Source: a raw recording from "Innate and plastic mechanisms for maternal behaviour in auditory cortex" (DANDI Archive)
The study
The authors use two-photon calcium imaging of excitatory or inhibitory neurons in the auditory cortex of female mice while playing pure tones, recorded pup distress calls and altered calls. They ask how much of the cortex's sensitivity to pup calls is innate, and how experience with pups and oxytocin shape it.

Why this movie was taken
It is one of many recordings made to follow sound responses in virgin females before and during co-housing with a mother and litter. Mouse NV25 (C57BL/6) was imaged in vivo 24 h after she first retrieved pups. Pitch-shifted versions of one pup call were played; the session name suggests call 71b shifted by 3, 6 and 9 semitones (our reading). Sound times are not stored. One grey panel shows a calcium indicator (type not recorded) in inhibitory neurons; a cell brightens as calcium rises with firing. The clip is raw frames 474-707 of 980, 3.9 frames per s, 0 to 59.14 s (clip time, not time from a sound). Centred running mean of 3 frames (0.8 s), slight smoothing, fixed contrast, 1.5-fold enlargement; motion and bleaching uncorrected. Brief events are blurred in time. Scale not recorded; the picture may be rotated or mirrored.

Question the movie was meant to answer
Do inhibitory neurons in auditory cortex change their calcium signal while pitch-shifted pup calls are played, and if so which cells and when?

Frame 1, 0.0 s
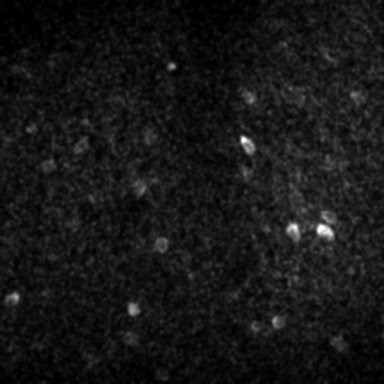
Scattered inhibitory interneurons in the auditory cortex of a live mouse express a calcium indicator, while the excitatory cells around them are unlabelled and unseen. These interneurons are driven by excitatory input from the thalamus and neighbouring pyramidal cells. When they fire, calcium enters through voltage-gated channels and the indicator brightens; the GABA they release restrains nearby neurons and sharpens when, and to which sounds, they respond. In other work, oxytocin and pup experience alter this inhibition so that pup calls drive cortex more reliably. Here, a day after the female first retrieved pups, pitch-shifted versions of one call test how far these cells tolerate a changed spectrum.

At this moment a sparse set of somata stands out. Three are bright, two of them close neighbours with a dimmer cell beside them, and a dozen or so others are faint. Several show a ring with a dark centre, as expected when the indicator fills cytoplasm but is kept out of the nucleus, a pattern typical of healthy cells. The bright cells may be firing, or may simply hold more indicator or higher resting calcium; one frame cannot separate these. The faint cells are probably near rest, which leaves them room to brighten if a call recruits them.

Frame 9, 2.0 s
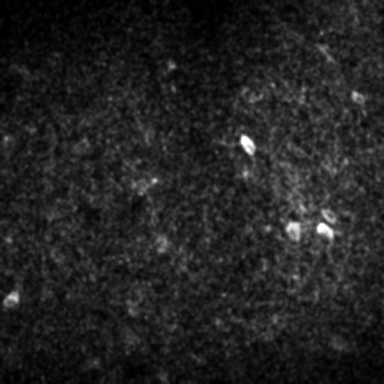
Inhibitory dendrites and axons across the field begin to load with calcium together, as expected if shared excitatory input reaches many interneurons at once. Up to about 1.3 s the signal between somata is flat; it starts to climb near 1.5 s and is about 60% higher by 2.0 s. Most of the haze is probably fine neurites of the labelled cells, too thin to resolve singly. The elongated bright cell, the close pair and their dimmer neighbour rise with it.

Several faint somata on the opposite side become hard to see, but most of them keep their own signal; the neurites around them brighten and bury their outlines. One round soma in the lower field really does dim, from the first frame onward, as calcium clearing from an earlier bout would do. The cells keep their places to within a fraction of a soma width, so a large tissue shift is unlikely, though a slight change of depth cannot be excluded.

A sound could drive so broad a rise, and so could movement-related arousal, which excites several interneuron types in other cortical areas (PMC5030095). With no sound times, one event cannot choose between them.

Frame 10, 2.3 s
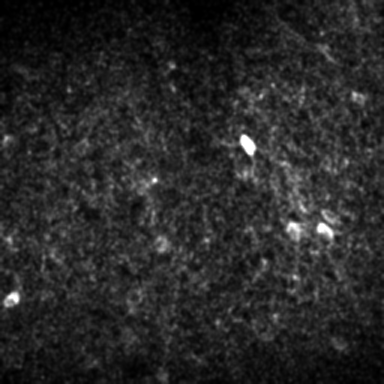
The shared calcium rise is still growing, and two interneurons stand out within it: the elongated one and a solitary one at the far edge of the field. In about a quarter of a second the signal between somata reaches roughly twice its resting level. The elongated soma brightens until its nucleus is hidden by display saturation, and a thin process, probably its dendrite, becomes clear beneath it as calcium enters there too. The solitary cell brightens in place while keeping its dark nucleus, which favours firing.

The response is not uniform. The close pair changes little beyond the added haze, and their dimmer neighbour begins to fall. Selective excitatory drive, or differences in how readily each interneuron type is recruited, would give this split. Fine neurites emerge elsewhere because they fill with calcium, while the cells hold their positions. Whether a call triggered the event cannot be told from this one wave.

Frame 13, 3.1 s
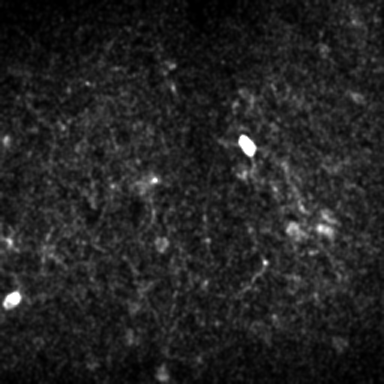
The shared wave crests and starts to fade, while calcium in the elongated and solitary interneurons stays high. The signal between somata peaks near 2.6 s, at about twice rest, and is already falling by 3.1 s. The solitary soma climbs on to about three and a half times its resting signal near 2.8 s, until its nucleus is almost lost, and the elongated one stays saturated. Somata integrate many spikes and clear calcium more slowly than thin neurites, so they would outlast the haze.

A thin process ending in a bright spot lights up below the pair and another spot appears in mid-field; both rise and fall close to the wave, as neurites filling with calcium would.

The pair drops slightly below its starting level by 3.1 s, and one member changes from a crescent to two lobes. Calcium decay alone would not reshape a cell, so a slight movement, in depth or within the plane, probably accompanies this large wave. It is too small to explain the doubling of signal over the whole field. The pair could also be inhibited by its active neighbours, but the shape change makes that hard to claim.

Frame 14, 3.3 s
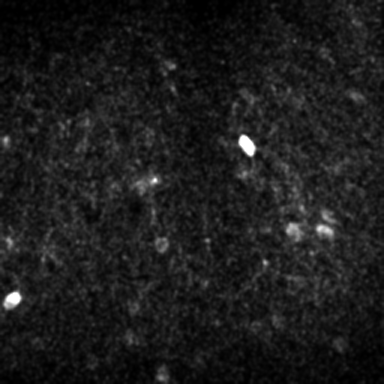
The shared calcium wave is clearing, quickly from neurites and slowly from the two strongest somata. In about a quarter of a second the signal between cells falls from about 1.7 to 1.3 times rest. The thin process below the close pair fades along most of its length, and the strand of neurites between the pair and the elongated cell dissolves into haze. Thin processes have a large surface for their volume, so pumps empty them fast.

The elongated and solitary somata are still near their peaks. If the tissue were merely returning to an earlier depth, all structures should revert together; staggered decay points to calcium clearance from cells that fired. The elongated soma is saturated and could hide a change.

The two-lobed member of the pair becomes a smooth crescent again and the mid-field soma shows a clearer ring around its nucleus. The first probably marks the end of the slight movement, while thinning haze helps both outlines stand out.

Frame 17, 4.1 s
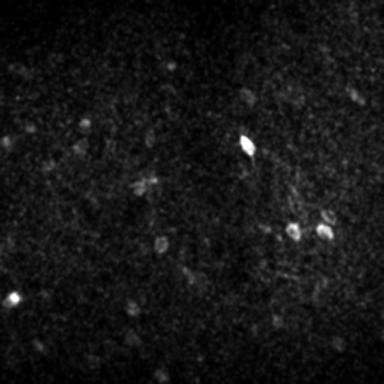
Neurites have returned to rest, while the two most strongly driven interneurons are still clearing calcium. From 3.3 to 4.1 s the signal between somata falls to its starting level, and faint somata on the opposite side, veiled by the haze since about 2 s, show their outlines again. Both members of the close pair regain crisp rims around darker nuclei and their dim neighbour becomes a ring.

The solitary interneuron dims progressively, its saturated area shrinking to one side of the soma, at a pace that fits calcium clearance over one to two seconds. The elongated soma stays saturated, so its decline is hidden here. The pair now sits slightly below its level before the wave, which could be a small residual shift or mild inhibition.

A small soma across the field is brighter by 4.1 s than at rest, after the neurites have quietened. It is probably beginning a bout of its own, which would mean local circuits stay active after the shared input ends.

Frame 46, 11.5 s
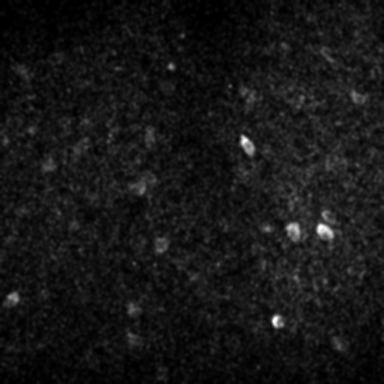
Individual interneurons now fire at different times. A soma below the close pair, faint at 4.1 s, starts to brighten near 4.6 s, peaks near 6 s, fades by 9 s and is bright again by 11.5 s. Its position holds and the pair stays nearly steady, so two bouts of firing explain this. The small soma that had begun to brighten by 4.1 s stays active until about 6 s. A soma at the far edge above the pair peaks near 5.6 s and another in the lower field near 6.4 s; both then fade.

Several of these bouts cluster around a weak rise of the neurites, about a quarter above rest near 6.4 s, when the elongated cell also brightens a little. Modest shared excitation, weaker than the wave at 2.6 s, could recruit a different set of interneurons.

The elongated interneuron dims by 5.4 s, revealing its nucleus, and the solitary cell falls over several seconds. Calcium clearance after firing fits both, so abundant indicator alone does not explain the elongated cell's earlier saturation. Repeated calls or spontaneous activity could produce the bouts; without sound times, neither can be chosen.

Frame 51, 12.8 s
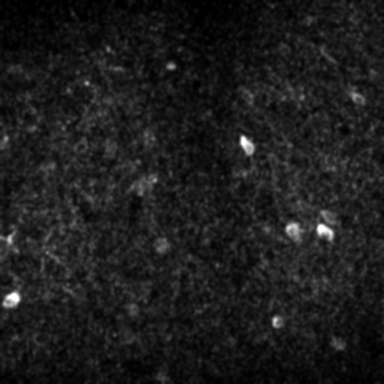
A second shared calcium wave begins, and the solitary interneuron again joins strongly. The signal between somata leaves rest near 12.0 s and is about a third higher by 12.8 s, smaller than the first wave. From 12.3 s a branched process and finer neurites light up on the solitary cell's side. Its soma stays modest through 12.0 s, then brightens steeply to near saturation without moving, while the elongated cell gains about 30%.

The close pair keeps its shape and place throughout, so the neurites appear because calcium enters them and not because a new optical slice comes into view. Faint round somata lose contrast against the brighter surround without losing their own signal. The soma below the pair dims and regains its dark nucleus, so its second bout is ending as the wave rises, which sets it apart from the cells the wave recruits.

The wave comes about 10.2 s after the first. A repeated sound could pace it, as could recurring arousal or movement. Two events are too few to decide, but the solitary cell's repeated rise makes it a candidate for a sound response.

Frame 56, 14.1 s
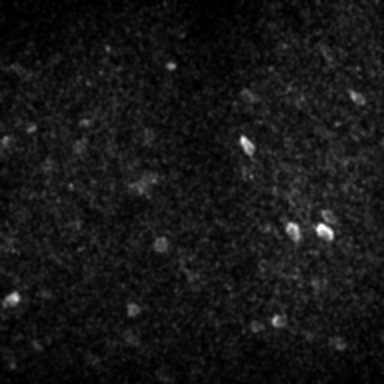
The second shared wave ends, with neurites clearing calcium before the solitary soma does. The branched process and fine neurites on the solitary cell's side hold through 13.1 s, then are largely gone by 13.6 s, and the signal between cells is back near rest by 14.1 s. As the haze lifts, the ring in mid-field and a soma in the lower field stand out again; the pair never changed shape.

The solitary interneuron peaks near 13.1 s at about three times its resting signal, slightly after the neurites, and loses about half of that rise within 0.8 s. A lag and slower decay in the soma fit calcium clearance after firing, although the temporal averaging blurs the exact order. A soma at the edge of the field on the same side also crests near 13.3 s. The elongated cell, which rose little, is already close to rest.

The solitary cell has now taken part in both waves, and the interneuron below the pair in neither. That is selective recruitment, but nothing here identifies the trigger.

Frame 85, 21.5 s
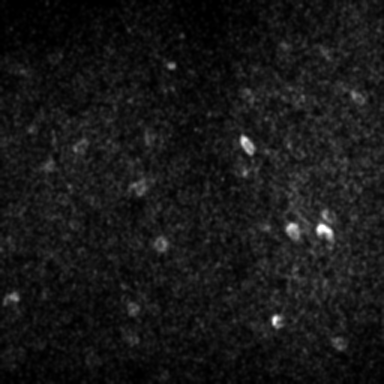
The interneuron below the close pair is active for most of this interval, while the shared waves are absent. Its soma dims to about 15 s, brightens by 15.9 s, fills its dark nucleus at its strongest near 17.7 s, dips by 18.9 s, then rises again near 19.7-20.0 s and is still bright at 21.5 s. The pair keeps its place and no neurites flood in, so repeated firing explains this train of peaks. The merging bouts suggest a cell that bursts every few seconds under steady drive, or receives frequent input of its own.

Its strongest phases, near 6, 11.8 and 17.7 s, are about 6 s apart, but the extra peak near 20 s breaks that spacing. Repeated sounds or spontaneous activity could each produce it.

Near 17 s a lower-field soma and the small soma between the solitary and mid-field cells brighten too, with a slight rise in the neurites, so modest shared input may arrive then. The solitary soma is a dim crescent except for a small rise near 17.9 s, and the elongated cell shows its nucleus, both consistent with cleared calcium.

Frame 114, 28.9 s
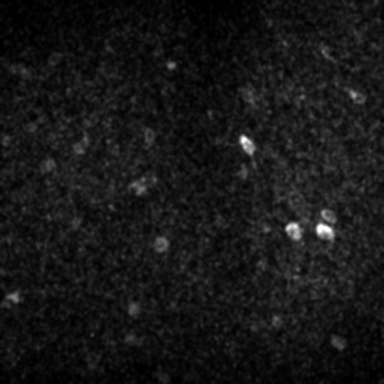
A weak shared wave passes near 23 s, and the interneuron below the close pair then fires a brief bout before falling quiet. The signal between somata rises by about a fifth from 21.5 to 23.0 s. The solitary cell gains roughly a third over the same time, the elongated one a little, and a spot on a process below the pair brightens; all are back near rest by 24 s. The pair holds its place, so this looks like the two earlier waves in miniature. It comes about 10.2 s after the second, as that one followed the first, which makes a regular external pacemaker, such as sound playback, more plausible.

The soma below the pair dims through the wave to about 24.1 s, brightens sharply by 25.1 s, has lost most of that signal by 26.1 s and is almost at background by 28.9 s, its quietest since about 5 s. A lower-field soma brightens at the same moment, near 25.3 s, so the two may share an input.

The cell below the pair is thus active between waves and not with them. Its bouts are too irregular to assign to calls; spontaneous firing, or input from a different circuit, remains possible.

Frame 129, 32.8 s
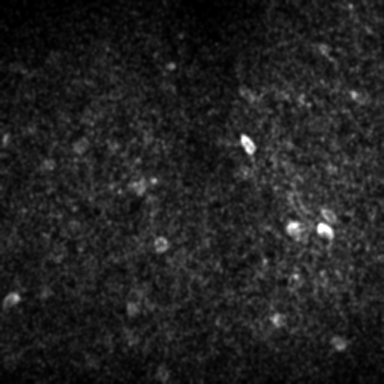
The interneuron below the close pair fires again, and then a new shared wave begins. Nearly silent until about 30.2 s, its soma starts to rise by 30.7 s, peaks near 32.0 s and is fading by 32.8 s. The pair and the mid-field ring cell remain visible in place during the rise, which fits calcium entry. The last two bouts are about 6.7 s apart, but the extra peak near 20 s still argues against a strict rhythm. The pair's dim neighbour also brightens slowly toward 30.2 s and fades, probably a separate bout.

From about 32.3 s neurites fill with calcium across the field, reaching about 60% above rest by 32.8 s. A strand lights up between the pair and the elongated cell, a spot appears below the pair, and the elongated and solitary cells start to rise. Faint somata blur because the surround brightens. A movement of a fraction of a soma width accompanies this, so small changes in the pair's outline should not be read as firing.

The wave starts close to 10 s after the weak one near 23 s, in keeping with repeated drive.

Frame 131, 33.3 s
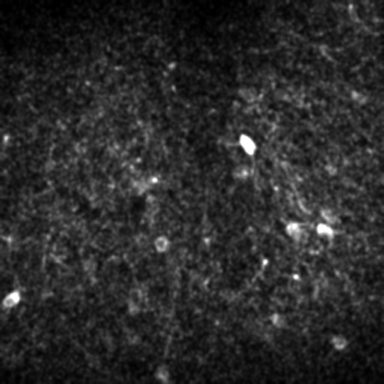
A third strong episode of shared interneuron activity reaches its peak, as large as the first. Within half a second the signal between somata climbs to about twice rest, with fine neurites and bright spots below the close pair and across the solitary cell's side. The same processes lit up in the first wave, as expected if the same set of cells is driven again. The mid-field ring cell stays crisp and nearly doubles its signal, and two somata at the lower margin brighten as well. Faint somata lose contrast in the haze without dimming.

The solitary interneuron goes from a dim crescent to a bright rim with a short process above it, as calcium fills cytoplasm and dendrite. The elongated soma saturates and hides its nucleus. A slight movement occurs here too, but it cannot double the signal of the whole field.

Waves near 2.6, 12.8, 23.0 and now 33.3 s are spaced by about 10.2 s each time. Such regularity is more like a sound played on a fixed schedule than self-paced movement, although a sound could act partly through arousal. The interneuron below the pair stays on the falling side of its own bout and again stands outside the wave.

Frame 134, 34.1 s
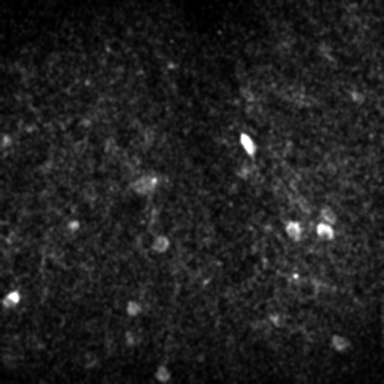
The shared wave is clearing from neurites while two other interneurons begin bouts of their own. From 33.3 to 34.1 s the signal between somata falls from about 2.1 to 1.5 times rest, and the processes between the pair and the elongated cell and on the solitary cell's side fade. A small round soma between the solitary and mid-field cells emerges by 33.8 s and strengthens through 34.1 s, when everything around it is dimming. A lower-field soma does the same. Rising somata against a falling background are hard to explain by refocusing and fit delayed firing, perhaps as inhibition from the first cells lifts or as the excitation spreads.

The solitary interneuron peaks near 33.5 s and then starts to lose signal, keeping its brightest side longest. The elongated soma narrows but stays saturated. Both outlast the neurites, as before, which fits slower calcium clearance from somata. The pair and its neighbour show fuller outlines as the haze thins and the slight movement ends. The interneuron below the pair dims steadily, with no new bout.

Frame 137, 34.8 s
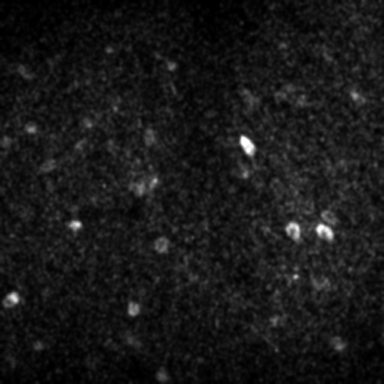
Calcium is clearing from the cells driven by the wave, while the small interneuron between the solitary and mid-field cells reaches the peak of a bout. Its soma, about 280 units of signal at rest on the same scale, is more than three times brighter by 34.6 s, when the neurites around it have nearly returned to rest. A lower-field soma crests near 34.3 s. Both peak about a second after the wave, so they may be recruited through a longer path, or released from inhibition by the cells that fired first.

The haze and remaining neurites thin steadily. As they do, both members of the close pair show crisp crescents around dark nuclei, their neighbour regains a ring, and faint somata on the opposite side emerge from the background. The solitary soma has lost about half of its rise, as after the second wave, and the elongated cell still hides its nucleus, the slowest of all to clear.

Below the pair only a faint arc of soma remains. That interneuron keeps falling toward its lowest level, so its own bout is over and it takes no part in this late activity.

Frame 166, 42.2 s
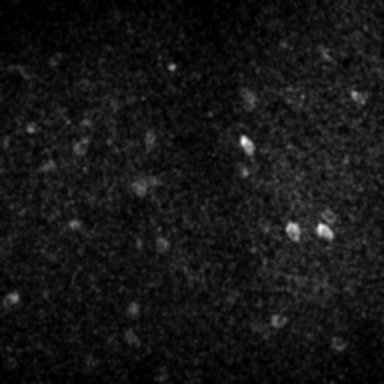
Several small interneurons fire in the seconds after the wave, some together and some in turn. A small soma on the solitary cell's side of the field brightens by 35.3 s, peaks near 35.8 s at about four times its resting signal and fades by 37.4 s. The small soma between the solitary and mid-field cells stays bright, peaks again near 37.6 s and then declines over several seconds, so it fires more than once.

The far-edge soma above the close pair and another small soma across the field rise together, with peaks near 37.9 s and again near 39.5 s, then fade by about 41 s. Two cells on opposite sides sharing two peaks suggests a common input reaching only part of the network. None of them moves, the pair stays visible and no neurites flood in.

The solitary cell dims and the elongated one shows its nucleus again, consistent with clearance. The interneuron below the pair rises only weakly near 36 and 39.4 s, so a 6-7 s rhythm finds little support here. These bouts fall between the roughly 10 s waves; they could be late consequences of them, responses to other sounds, or spontaneous activity.

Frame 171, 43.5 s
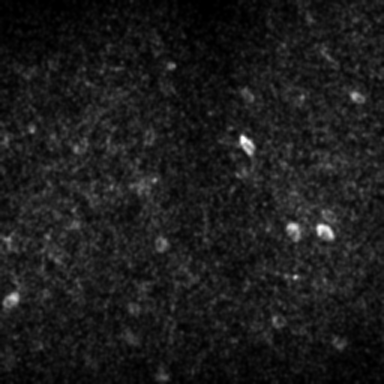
A fourth weaker shared wave is under way, with neurites and the solitary interneuron taking on calcium together. The signal between somata rises from about 42.5 s to a third above rest at 43.5 s. Neurites brighten on the solitary cell's side, a bright-tipped process lights up below the close pair and a thin process, probably a dendrite, shows below the elongated soma. The close pair keeps exactly its former shape and place, so calcium entry explains the new structures.

The solitary interneuron brightens steeply by 43.5 s, while the elongated cell gains little and its nucleus stays open. The first and third waves drove both cells strongly, so the response of each cell varies from wave to wave. If each wave follows a sound, the pitch played or the animal's state could set that balance.

The far-edge soma and the small soma between the solitary and mid-field cells rise briefly near 43.0 s, then fall. The interneuron below the pair brightens slightly near 42.5-42.8 s, at most a weak bout.

Counting the weak one near 23 s, five waves have now come every 10.2 s or so, near 2.6, 12.8, 23.0, 33.3 and 43.5 s. Timed playback is the likeliest pacemaker.

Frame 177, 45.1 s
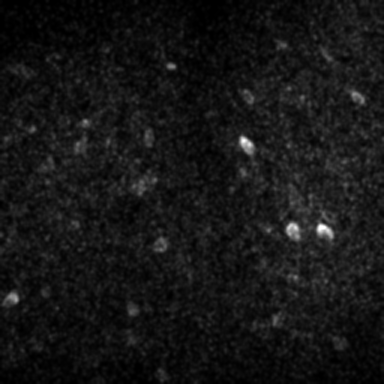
The fourth shared wave clears, and the solitary interneuron again outlasts the neurites. The haze and processes on the solitary cell's side thin from about 44.0 s and are largely gone by 44.8 s. The bright tip below the close pair peaks near 43.8 s, then falls to a faint patch. As the background drops, faint somata on that side and the small soma between the solitary and mid-field cells are visible again, without clear bouts.

The solitary soma peaks near 44.0 s at a little over twice its resting signal, about half a second after the neurites, and has lost half of that rise half a second later. The same order followed the second wave, and the pair does not change shape in either, so calcium clearance after firing is now much the better explanation. The smaller peak and faster fall here suggest fewer spikes than before.

The elongated cell rises only about 20% and settles with its nucleus partly visible, so it was weakly recruited. The interneuron below the pair shows no clear bout.

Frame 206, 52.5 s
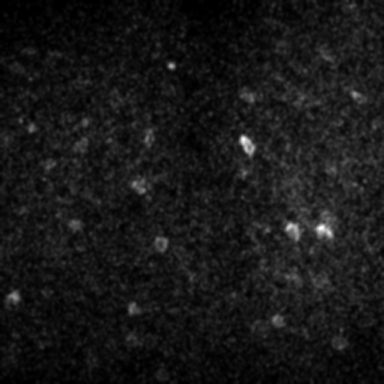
The interneuron below the close pair fires two further bouts, the second its strongest since about 32 s. Its soma, faint at 45.1 s, rises from about 46.5 s to a first peak near 47.9 s, drops back by 49.2 s, then peaks higher near 50.4 s and fades by 52.5 s. It does so with no rise in the neurites around it, so its drive is local or its own. The two peaks are only 2.5 s apart, which leaves no regular 6-7 s rhythm.

The far-edge soma above the pair brightens modestly near 47 s and again near 48.6 s. The small soma between the solitary and mid-field cells rises from 50.2 s and peaks near 51.5 s. Their different timing suggests separate inputs. The solitary cell stays close to rest.

From about 50 to 52.3 s the tissue probably does move, by a small part of a soma width. The pair dims by about a quarter near 51 s and one member turns two-lobed, then both recover. No flood of neurites comes with it, which shows that a small movement alone does not reproduce the shared waves. At 52.5 s the haze only just begins to thicken.

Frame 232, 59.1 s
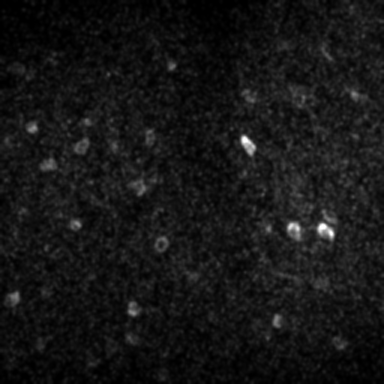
A final shared wave arrives on schedule, and several interneurons fire with it or after it. The signal between somata peaks near 53.3 s, about a third above rest and 10 s after the previous wave. The elongated soma saturates, gaining about three quarters, and neurites appear between it and the close pair; by 54.8 s they are gone and a trace of its nucleus returns. The solitary cell, prominent in the earlier strong waves, barely changes, so recruitment differs between waves.

A small soma across the field from the pair rises from 52.7 s, peaks near 54 s at about three times its previous signal, stays bright past 55 s and then decays. It far outlasts the neurites, so it fires strongly. A lower-field soma joins from about 54.3 s.

Near 57 s the elongated cell fires a second clear bout, about 40% up within half a second, without a flood of neurites. By 58 s the small soma across the field and a lower-field cell rise again, and the interneuron below the pair makes a weak bout. At the end faint outlines stand out against a quiet background.

Waves about every 10.2 s, sparing some cells and recruiting others, are what timed sounds would produce, but no sound record proves it.

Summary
Inhibitory interneurons in auditory cortex restrain neighbouring cells with GABA, shaping when and to which sounds cortex responds. Their firing admits calcium, which the indicator reports.

Two kinds of activity appear. First, shared waves load neurites across the whole field with calcium for one to two seconds. They peak near 2.6, 12.8, 23.0 (weak), 33.3, 43.5 and 53.3 s, about 10.2 s apart. Signal between somata doubles in the first and fourth of these, and rises by a fifth to two fifths in the others. The solitary interneuron reaches about 3.5, 3.2, 1.4, 3.3 and 2.4 times its resting signal in the first five and barely changes in the last; the elongated one gains most at 2.8, 33.3 and 53.5 s. Their somata clear calcium more slowly than the neurites.

Second, single interneurons fire between waves. The soma below the close pair peaks near 6, 11.8, 16-18, 20, 25.3, 32, 47.9 and 50.4 s. The far-edge soma peaks near 5.6 s and, together with a small soma across the field, near 37.9 and 39.5 s; that small soma fires again at 53-56 s. The soma between the solitary and mid-field cells peaks near 34.6, 37.6 and 51.5 s.

A large focal shift does not explain the waves: cells keep their places, the fine pattern of tissue is preserved, and in the weaker waves the close pair keeps its shape. A slight movement accompanies the two largest. A real movement at 50-52.3 s dims and reshapes the pair without lighting neurites.

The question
Yes, some inhibitory neurons change their calcium signal, and the best candidates for a sound response are the solitary and elongated interneurons and the surrounding neurites, at the wave times above. The evidence is regularity. In this recording the waves recur every 40 frames (the last about two frames early). In another mouse (NV47) played pitch-shifted calls, waves of the same kind recur every 40 frames and fall at the same point of the recording's frame count to within a frame. Independent animals would not share that timing by chance drift or self-paced movement; a common playback schedule is the simplest cause. A third mouse (NV41) showed one clear wave at this point and no sustained cycle, and this mouse's earlier recording with unaltered calls showed none.

The inference remains indirect. Sound times are not stored, so the delay from call to response and any preference for pitch cannot be judged. Sounds can also evoke small movements and arousal that change cortical activity (PMC13326863, PMC9905016), and the movie has no behavioural record. The soma below the pair changes clearly, but its bouts do not follow the waves.

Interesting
1. The waves vary in size and in which cells join: the solitary cell responds at 43.5 s while the elongated one hardly does, and the reverse holds at 53.3 s. If each follows a call, pitch tuning could explain this, and so could arousal. I am fairly confident of the timing, less so of the cause. Aligning all 980 frames to the playback log, sorted by pitch shift, would test it.

2. Small somata fire about one to six seconds after some waves, most clearly at 34-40 s. Delayed recruitment or release from inhibition could produce this, or coincidence. Confidence is low, because the late bouts do not follow every wave. Many more trials, with interneuron subtype markers, would decide.

3. The soma below the pair bursts repeatedly outside the waves while its bright neighbours stay steady. It may have its own input or intrinsic rhythm. I am confident of the calcium rises and of their irregular spacing. Silent trials and tracking of face and running would separate spontaneous from behaviour-linked firing; a calcium-independent second fluorophore would measure the remaining movement.

